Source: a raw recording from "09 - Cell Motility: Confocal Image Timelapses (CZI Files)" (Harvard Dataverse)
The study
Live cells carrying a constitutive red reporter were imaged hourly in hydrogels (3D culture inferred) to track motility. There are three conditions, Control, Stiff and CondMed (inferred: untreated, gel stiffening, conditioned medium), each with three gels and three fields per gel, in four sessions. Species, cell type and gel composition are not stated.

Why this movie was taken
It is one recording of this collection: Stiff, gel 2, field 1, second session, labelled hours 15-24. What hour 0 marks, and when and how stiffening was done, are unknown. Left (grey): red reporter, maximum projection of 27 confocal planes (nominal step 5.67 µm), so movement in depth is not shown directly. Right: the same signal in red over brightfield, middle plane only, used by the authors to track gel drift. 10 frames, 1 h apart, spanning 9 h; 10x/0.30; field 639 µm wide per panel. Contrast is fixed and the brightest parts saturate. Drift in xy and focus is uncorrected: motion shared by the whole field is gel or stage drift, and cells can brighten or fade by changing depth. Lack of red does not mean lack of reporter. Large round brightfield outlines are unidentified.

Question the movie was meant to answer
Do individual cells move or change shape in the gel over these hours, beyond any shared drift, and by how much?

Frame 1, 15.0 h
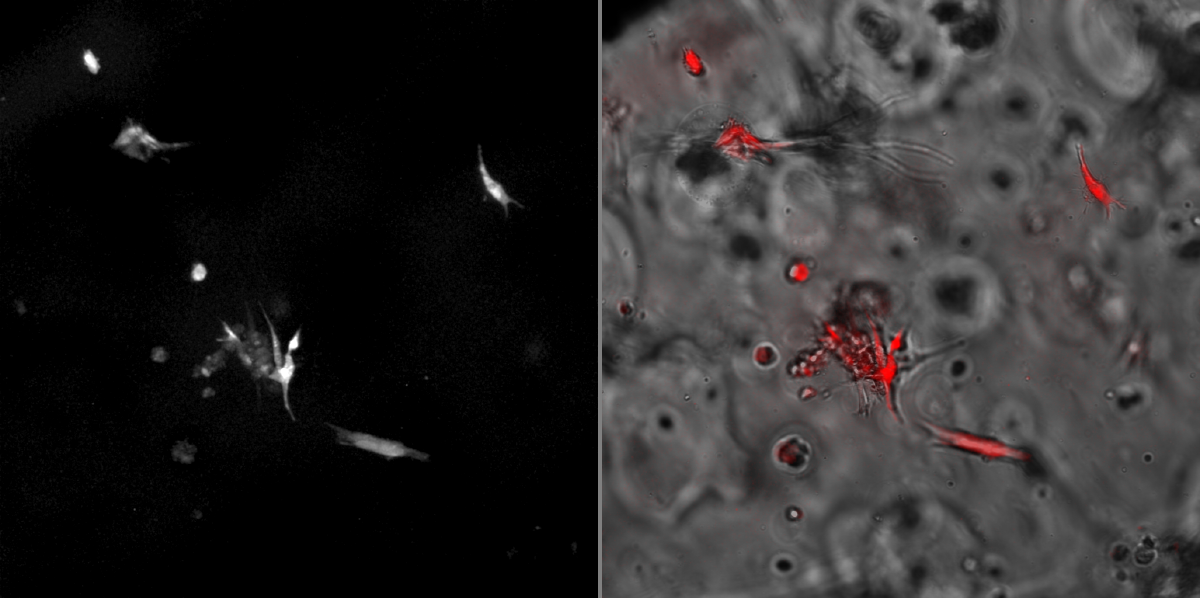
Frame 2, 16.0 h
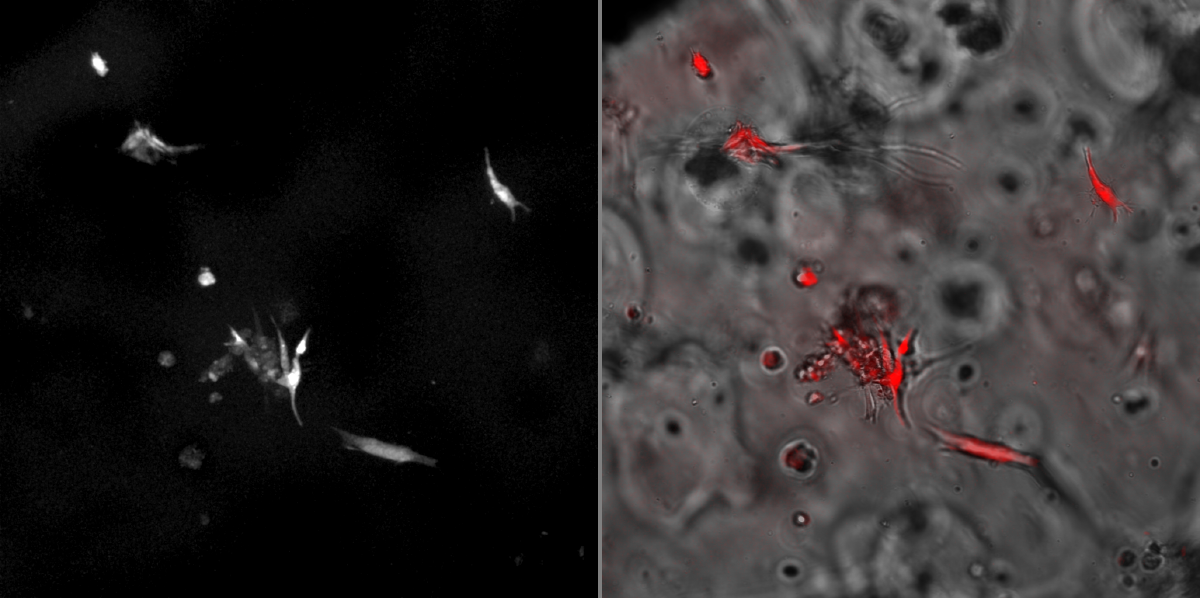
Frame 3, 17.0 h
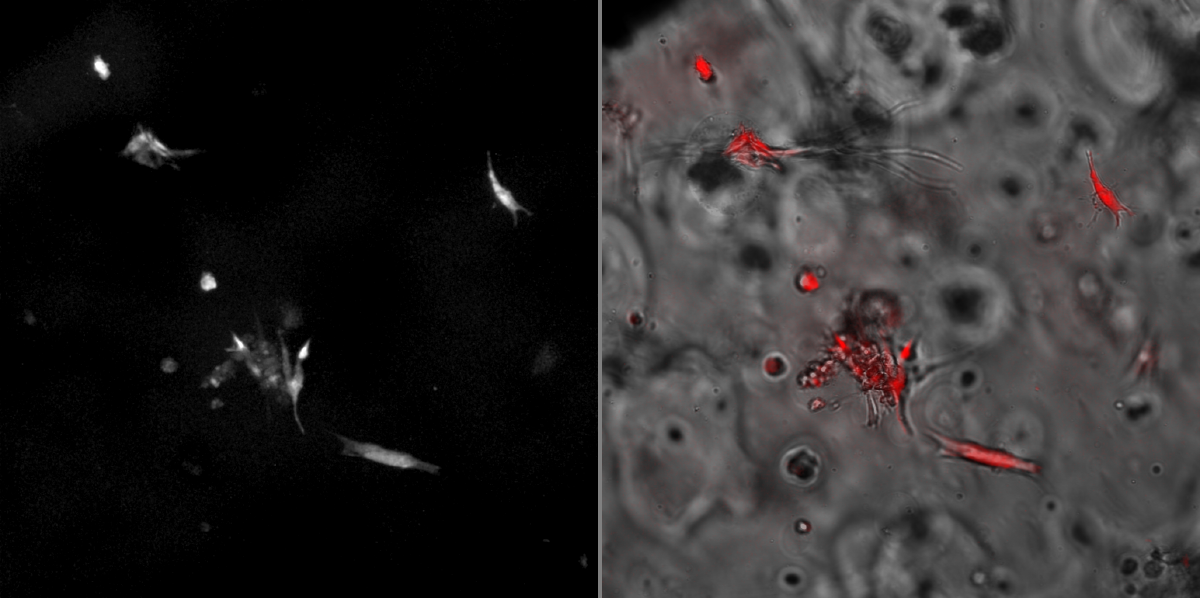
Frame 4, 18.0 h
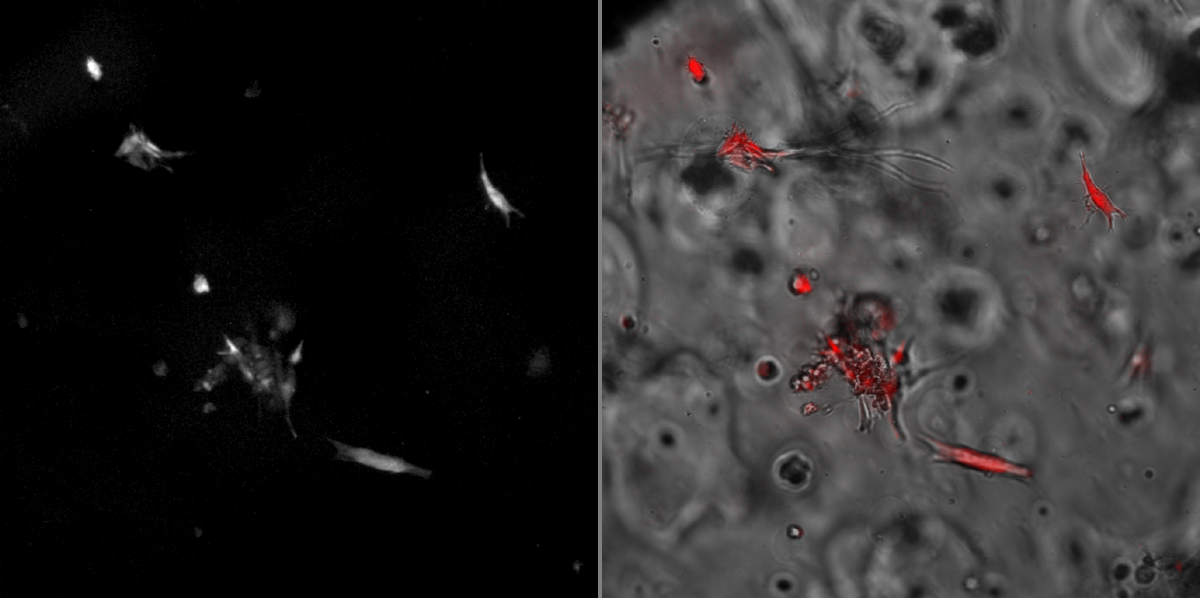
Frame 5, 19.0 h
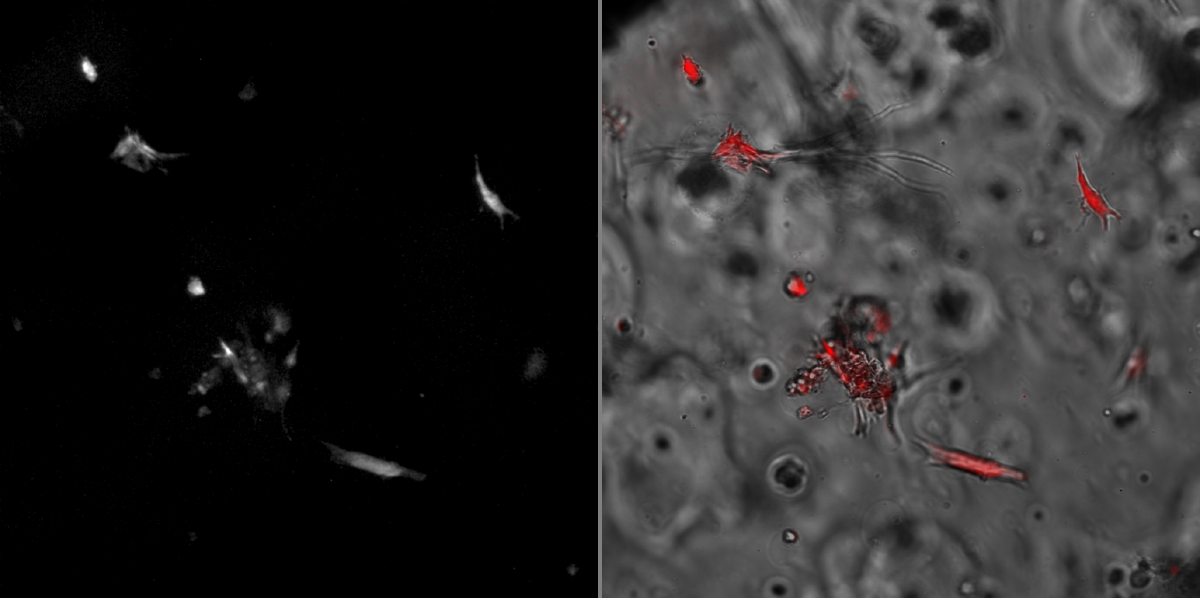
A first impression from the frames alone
The gel stretches mainly along one direction and then settles. Measured in the notes: features spread by about 4 per cent along one direction, nearly all by 21 h, with lower features moving about 34 µm and upper ones about 18 µm. The other two stiff gels examined also expanded by 2-3 per cent, while the control and conditioned-medium fields examined changed by less than 1 per cent. Inference: swelling, stress relaxation, uneven detachment from the dish or ongoing network reaction could cause it. Cells may thus experience slow strain as well as stiffness, which would confound the comparison.

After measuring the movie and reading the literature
Stiff gels slowly stretch while being filmed
In one field from each of three "Stiff" gels the material grew sideways by up to about 4% over nine hours and carried its cells along, while fields from two control gels did not, so some apparent cell movement in these stiff-gel fields is the gel itself deforming.

What cannot be tested comes first: gel thickness, attachment, modulus, stiffening time and cell-free Stiff gels are missing, so the cause is inferred. With three Stiff and two Control gels, one field each, the link to condition is suggestive (exact p no better than 0.1).

Cells in a hydrogel are carried by whatever the gel does. The first reader proposed that this gel stretches about 4% along one direction and then settles. In this field that is confirmed. Brightfield tracking from 15 to 24 h gives +4.0% along an axis 6 degrees from image-vertical and -0.2% across it (95% 3.75-4.17% vertical). It reaches 3.8% by 21 h and stops near 4.0%. Five red cells in the fluorescence panel give 4.6%, though this depends on one cell for its horizontal lever. Patches away from red cells, and sharp and blurred patches separately, agree. Known artificial warps are recovered.

Expansion appears in 3 of 3 Stiff fields (3.7/1.3% and 3.1/1.7% in the others) and 0 of 2 Control fields, which shrink 0.4-0.7% vertically. Only 2 of 3 Stiff fields have a clear preferred direction, and only this one is nearly one-directional; gel 3 is uneven and its axis depends on the method. The conditioned-medium field does not expand but is too poorly tracked for a value, so the reader's '<1%' is not confirmed there.

Projection cannot have produced it: the main measurement uses a single brightfield plane, although that plane can change depth as the gel moves. Magnification change should be equal in both directions. Tilt would need about 16 degrees; the bottom softens slightly more than the top, far less than expected, but depth was not measured directly. Swelling, or release of swelling stress, under uneven constraint fits best. More crosslinking usually lowers swelling (PMC6473751), so the chemistry is unexplained.

The practical consequence is computed, not shown in the authors' analysis. After one rigid drift correction, a passive object would still appear to move 6.5 um on average and up to 14 um over nine hours in this field (7.4/16 and 6.6/14 um in the other two Stiff fields), against 0.6-1.1 um on average in the two controls. The five red cells retain 1.2-9.8 um after rigid but 1.3-3.3 um after affine correction. A rigid correction would therefore inflate motion in these Stiff fields.

That swelling covaries with stiffness, confounds it and orients cells is published (PMC9036035). What is left as new is the live strain course in a motility recording. No cell response to the strain was tested.

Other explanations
(1) Magnification change with focus or heating: would be equal in x and y; main shows 4.0 versus -0.2%, controls do not expand. <3% for the main field; a small isotropic part in gels 1 and 3, where focus did change in gel 1, is not excluded. (2) Scanner y-calibration drift: may explain the shared control shrinkage (0.2-0.3% in the first hour, then -0.3 to -0.7%); wrong sign and several times too small. <2%. (3) Static lens distortion crossed by a drifting field: main moved only about 26 um, too little for 4%; in gel 3, which moved 132 um, it could contribute. <2% main, perhaps 10% as contributor in gel 3. (4) Tilt or buckling: 4% needs about 16 deg of flattening, about 180 um across the field (geometry). Fine contrast changed by log2 -0.13 at the top and -0.41 at the bottom; synthetic blur of only 1 px gives -0.45, so the bottom did soften slightly, but far less than such a height change should cause. Direct z data were not available. About 5%. (5) Shear/parallax between depths: sharp and blurred patches give the same strain and shift; neighbours nevertheless differ by a median 1.2 px against 0.3-0.6 px in controls, so some depth-dependent motion may be present. <5% as main cause. (6) Cells pulling: cell-free patches agree, though brightfield cells without red were not all masked; pulling should shorten the field. <3%. (7) Drift during scanning: negligible at a few um per hour. (8) Stress relaxation, detachment or continuing reaction versus swelling: not separable.

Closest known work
Nearest: PMC9036035 (opened, passages): Long et al. state that swelling covaries with stiffness in commonly used synthetic gels and confounds stiffness comparisons, and show cells elongating along the swelling axis set by rigid boundaries. Same: directional swelling as a confound of stiffness. Differs, and what is left as new: an hour-by-hour strain field in a live motility recording and its size relative to cell tracking error; they measured swelling ratios and cell shape after 3 days. PMC9364318 (opened, passages): swelling-mediated tensile strain aligns cells at dentin; calls for particle-tracking strain maps; strain there is modelled. PMC6473751 (opened, passages): enzyme-stiffened PEG gels swell LESS after stiffening (volumetric ratio about 36 to 12), with about 3 h diffusion plus 3 h reaction; similar timescale, opposite volume change. PMC4764908 (opened, only reference-list matches for swelling): in situ stiffening, no relevant text seen. PMC10555834 (abstract only): deformation mapping in expansion microscopy gels.

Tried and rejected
Tested and rejected as the main cause in this field: isotropic magnification, common scanner drift, depth parallax (sharp versus blurred patches), cell traction (cell-free refit), tracker bias (synthetic warps). Tilt is made unlikely by contrast only, not by z data. Simple exponential kinetics gave 5.2, 5.7 and 1.7 h, but the first two curves are sigmoidal, so no common time constant is claimed. CondMed strain over 3 h intervals is unreliable (residuals 1.9-3 px, moving and refocusing structures). In Stiff gel 3 the top of the field is poorly tracked because about 130 um of drift carries it out of view. Still points are long linear extrapolations and only indicative.

